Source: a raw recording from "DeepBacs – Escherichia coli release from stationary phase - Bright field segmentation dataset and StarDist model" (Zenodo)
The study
The authors imaged live wild-type E. coli MG1655 (CGSC #6300) from an overnight culture in bright field, outlined cells by hand in separate still images, and used these to train a StarDist network to segment cells. Seven fields were also deposited as time series.

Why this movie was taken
It is one of those seven fields, all under one condition with no separate control. Grey is transmitted light in one focal plane (100x oil objective); there is no fluorescent marker. There are 20 frames at a nominal 2 min interval, 0 to 38 min from the start of imaging. The field is 480 x 480 px, about 51 µm wide at the authors' 0.106 µm per pixel; the file header instead says 0.158. The delay between release and the first frame, the medium, mounting and temperature are unknown, and no stimulus during imaging is recorded. The series was stabilised and cropped, so overall drift is removed. Focus varies across the field and between frames, changing how dark or sharp cells look. A dark smudge at upper left and specks that recur across fields are probably dirt in the optics.

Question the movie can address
What, if anything, changes in the size, shape, number and arrangement of the cells over this period, and do all cells behave alike?

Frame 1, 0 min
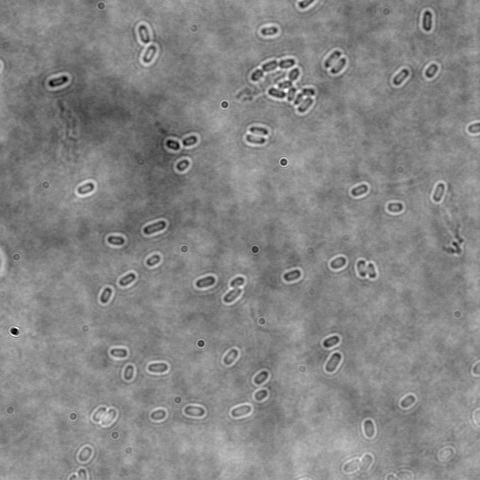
These are wild-type *E. coli*, rod-shaped bacteria bounded by an inner membrane, a peptidoglycan wall and an outer membrane. A growing rod inserts new wall along its sides, guided by MreB, so it lengthens at nearly constant width; FtsZ then assembles a midcell ring that directs division. When nutrients run out, cells typically finish dividing without regaining length and become short, with fewer active ribosomes and RpoS-driven stress protection. Fresh nutrients reverse this, but not always after the same delay. Exit can pass through a phase with no gain in mass, then one in which cells enlarge without dividing; in cells moved to arabinose medium, ribosomal promoters rose only in the second phase [PMC3918108]. In rich medium, young stationary cells of this strain resumed growth at once and then accelerated, while older cultures contained late and non-growing cells [PMC8858994]. The movie can test whether these cells elongate and divide within 38 min, and whether they do so together.

The population now looks like cells fresh from stationary phase: mostly short, stubby rods, roughly 1.5 to 2.5 µm long at the authors' scale, with few obvious midcell constrictions. Lengths already vary, so the cells probably do not start from equal points. Most lie singly; some sit in end-to-end or side-by-side pairs, and about ten form a loose cluster. Such contacts could be recent sisters or chance settling. The darker ends in many rods could reflect dense polar cytoplasm, but focus alters them too. A single frame cannot show whether growth has begun.

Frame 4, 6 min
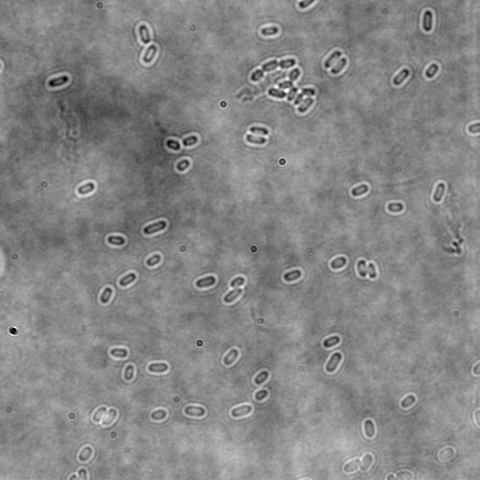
The cells are not yet growing at a rate that single rods reveal: over 6 min they average only about 1% longer, roughly 0.02 µm, no more than focus could produce, and none constricts or divides. A 2 µm rod doubling every 20 to 30 min would gain roughly 0.3 to 0.5 µm in this time, so fast growth is absent. A true lag or a very slow start would both look like this, as would poor medium, low temperature or non-viable cells.

The cluster gives the first hint of movement. The rod standing almost upright beyond the inner end of the cluster's lower-left rod pivots by about 8°, while isolated rods turn less than 2° and the side-by-side pairs stay parallel. Elongating neighbours confined against a surface would push each other in this way, but cells settling or relaxing after mounting could too, so one pivot does not prove growth. The small round specks move together relative to the rods, supporting optical dirt rather than minicells.

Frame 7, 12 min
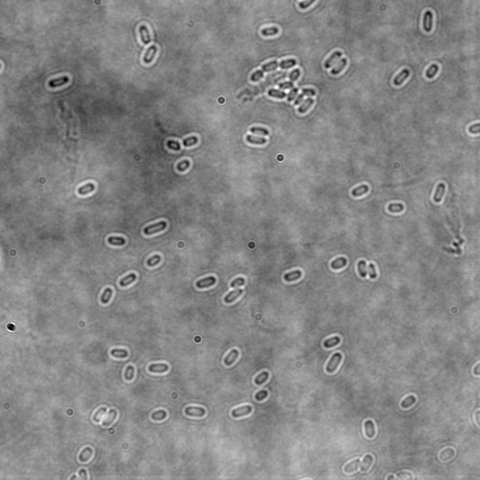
The population may be starting to elongate, very slowly: averaged over 32 rods, length is now about 2% above the start, some 0.03 to 0.04 µm per cell. Most rods share the same sign, but the gain is too small to trust in any one cell, and slight broadening of the outlines shows that focus supplies part of it. Taken at face value it means one doubling in about 400 min. A 2 µm rod doubling every 20 to 30 min would have gained 0.6 to 1 µm, so no cell has resumed fast growth, and none constricts or divides.

The loose cluster gives independent support, because focus cannot rotate a cell. The pivoting rod has now turned about 15°, the rod beside it about 8°, and the lower-left rod about 5°, while isolated rods and side-by-side pairs keep their angles. This is what slow elongation among touching, confined rods should do, though settling remains possible. No cell visibly lyses, so envelopes appear intact. So far no cell stands out as an early starter.

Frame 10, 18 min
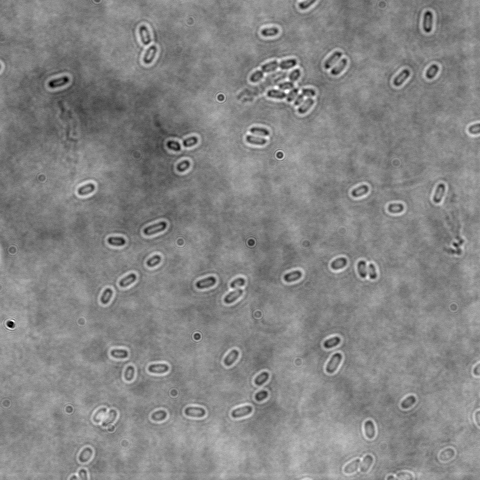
The cells now appear to be leaving lag together: the average rod is about 3% longer than at the start, and nearly all of the 32 rods measured share the gain. Over the last 6 min they added about 1.5%, equivalent to one doubling in about 270 min. Outlines have also broadened by about 2%, so focus may account for part of the change. No rod constricts or divides, which fits the stage described in other work when mass rises before the first division; in that study, on arabinose, ribosomal promoters switched on as enlargement began [PMC3918108]. Nothing here reports ribosomes or gene expression.

A cell that had resumed 20 to 30 min doublings at 12 min would already be about 15 to 23% longer, and none is. A gradual start is not unusual: in rich medium, cells of this strain from 12 h cultures resumed growth at once but took about 60 min to reach their fastest rate [PMC8858994]. The cluster keeps adjusting, with the pivoting rod turned about 17° and the lower-left rod about 7° from their starting angles, consistent with neighbours pushing as they lengthen.

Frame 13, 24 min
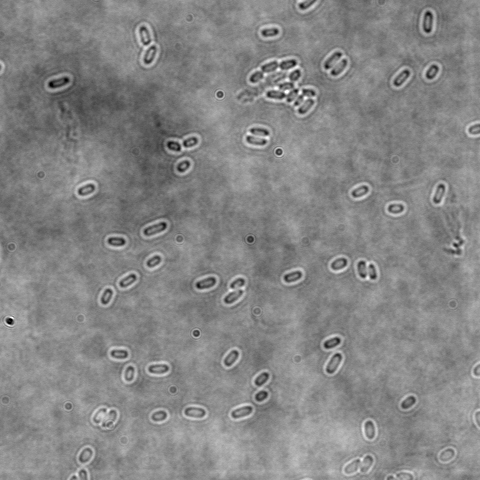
The rods are now clearly elongating, still slowly: on average they are about 5% longer than at the start, roughly 0.09 µm, and every one of the 32 rods measured has gained. The isolated rod at upper left has gone from about 2.07 to 2.22 µm and the longest isolated rod from 2.39 to 2.52 µm. Over the last 6 min the gain is about 1.6%, or one doubling in about 265 min, so wall insertion is probably under way along the sides without a fast start in any cell. None constricts or divides, suggesting that few, if any, entered the movie with a nearly finished septum.

In other work *E. coli* given richer nutrients widened as well as lengthened [PMC5467245]. Outlines here are about 3% broader, only 0.02 to 0.03 µm, which focus could produce, so widening is unresolved. The cluster continues to rearrange: the lower-left rod has moved outward by nearly 0.2 µm and turned 10°, and the rod closing the other end of the arch swings about 8° in these 6 min. Isolated rods hold their angles, so the motion is local to touching cells. No early riser has separated from the rest.

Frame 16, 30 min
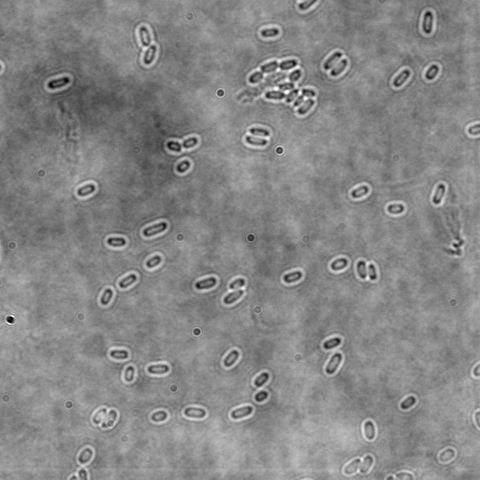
Elongation continues and is shared by the whole measured population: each of the 32 rods gains between 24 and 30 min, by a median of about 1.8%, which brings the average to about 7% above the start. The longest isolated rod goes from about 2.52 to 2.58 µm, and the lower member of the side-by-side pair below the cluster from about 2.14 to 2.21 µm. This corresponds to one doubling in about 230 min, so growth is still far below the 20 to 30 min doublings of fast-growing cells. No rod constricts or divides. Gain in every cell argues against a large dormant or dead fraction.

Touching cells now show the pushing more plainly. In the end-to-end pair at upper left the facing poles begin to slide past each other, and the cluster's lower-left rod has moved outward by about 0.25 µm, while side-by-side pairs lengthen in parallel without turning.

A pale, grainy body within the cluster lacks the dense interior of neighbouring rods and does not change. It may be a lysed cell's remnant or debris holding the cells together, but it has been there since the start, so it is not evidence of new death.

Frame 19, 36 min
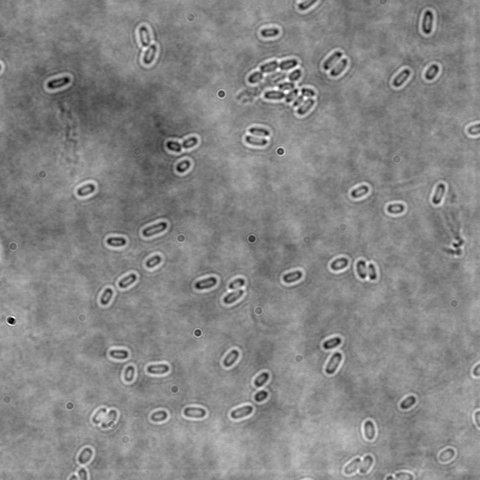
Growth is speeding up: between 30 and 36 min every measured rod lengthens again, by a median of about 2.5%, more than in any earlier 6 min, equivalent to one doubling in about 165 min. The average gain since the start is now about 10%. The longest isolated rod has gone from 2.39 to 2.66 µm and the cluster's lower-left rod from about 1.81 to 2.04 µm. Acceleration is what cells should show as they rebuild biosynthetic capacity and insert wall faster. Water uptake alone is a poor explanation, since it should swell cells soon after a shift and then level off. No rod divides or deepens a midcell constriction, so the cells are adding mass ahead of their first division.

The contacts respond as expected for confined, lengthening rods. In the upper-left pair the facing poles now lie partly side by side and the upper rod has turned about 7°; the cluster's lower-left rod has turned about 16° and moved outward by about 0.3 µm. Rods with short and long starting lengths gain in similar proportion, and no cell has clearly run ahead of the rest or stayed behind.

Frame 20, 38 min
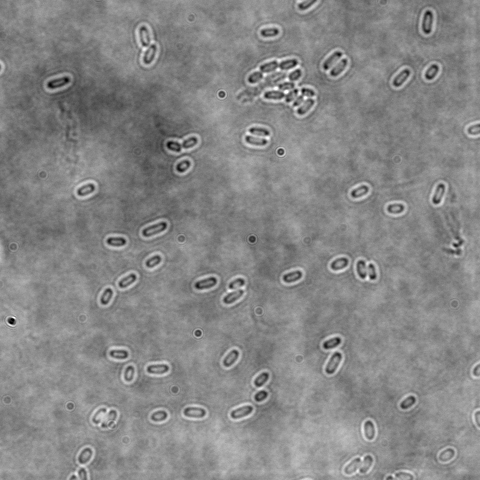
The cells end the movie elongating slowly and without division. The last 2 min add about 0.8% on average, close to the limit of what can be measured but in line with the preceding rate. No rod constricts, divides or lyses.

Over the whole movie the median rod grows from about 1.75 to 1.97 µm, roughly 10%, with single rods gaining about 6 to 15%. Outlines also broaden by about 5%, which focus could explain; discounting all of that still leaves about 7% of lengthening, and every one of the 32 rods measured gains. Growth accelerates, from one doubling in about 330 min over the first 18 min to about 195 min over the last 18. Cell number holds steady, and only touching cells change arrangement, by turning and sliding against each other.

The rods therefore behave broadly alike: none stays dormant and none races ahead, although modest differences in rate would be hard to separate from focus. This matches cells in the enlargement phase before the first division. Poor medium, cold or simply the early part of acceleration could keep growth this slow, and nothing here reports ribosomes or metabolism. Longer imaging with a ribosomal reporter could separate these.

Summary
*E. coli* lengthens by inserting new peptidoglycan along its side wall and divides through an FtsZ ring at midcell. Exit from stationary phase can include a phase in which cells enlarge before they divide [PMC3918108], and this movie shows such enlargement. At 0 min the cells are short rods, median about 1.75 µm, without obvious constrictions. At 6 min any gain is about 1% and cannot be told from focus. The average then rises to about 2% at 12 min, 3% at 18, 5% at 24, 7% at 30 and 10% at 36 to 38 min. Every one of 32 rods measured gains, by about 6 to 15%. Outlines also broaden by about 5%, possibly through focus, but discounting all of it leaves about 7% of lengthening. The pace rises from one doubling in about 330 min over the first 18 min to about 195 min over the last 18. No cell divides or clearly constricts. The population is therefore growing slowly and accelerating before its first division, though the frames cannot show its metabolic state.

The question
The movie largely answers it. Length increases in all measured rods. Cell number and rod shape stay constant, with no division or lysis; true widening is unresolved. Arrangement changes only where cells touch: rods in the cluster turn by up to about 24° and the end-to-end pair at upper left slides, while isolated rods keep position and angle within about 5° and side-by-side pairs stay parallel. The cells behave broadly alike. Short and long rods gain in similar proportion, no measured rod stays dormant, and none resumes 20 to 30 min doublings. Modest differences in rate cannot be separated from focus. Two other fields of the dataset show similar gains of about 9 to 11%. Such a uniform start resembles this strain after 12 h of culture in rich medium, when over 98% of cells resumed at once and took about 60 min to reach full speed, rather than older cultures with late and non-growing cells [PMC8858994]. Whether the slow pace here reflects early acceleration, medium or temperature is unknown.

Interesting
1. Touching rods push and slide past one another. The cluster's lower-left rod turns about 16° and moves outward by about 0.3 µm, the rod beyond its inner end pivots about 15° by 12 min and 24° by 38 min, and the facing poles of the upper-left pair slide side by side after 24 min. Elongation under confinement is the likely cause, since isolated rods do not turn, but the early pivot, before much growth, could include settling. Confidence is high for the movement and moderate for the cause. Tracking poles in longer movies, with and without a wall-synthesis inhibitor, would test it.

2. A pale, grainy band lies within the cluster from 0 min and keeps its pattern throughout. It could be a cell ghost or matrix holding the rods together. Confidence is low. Membrane, DNA and propidium iodide stains would identify it.

3. Many rods keep darker ends and a paler middle throughout. Stationary-phase cells do keep nucleoid and ribosomes strongly segregated [PMC7298701], so this could reflect a central nucleoid with dense polar cytoplasm, or protein aggregates, but optics can mimic it. Confidence is low. DNA and ribosome labels with focal stacks would decide.

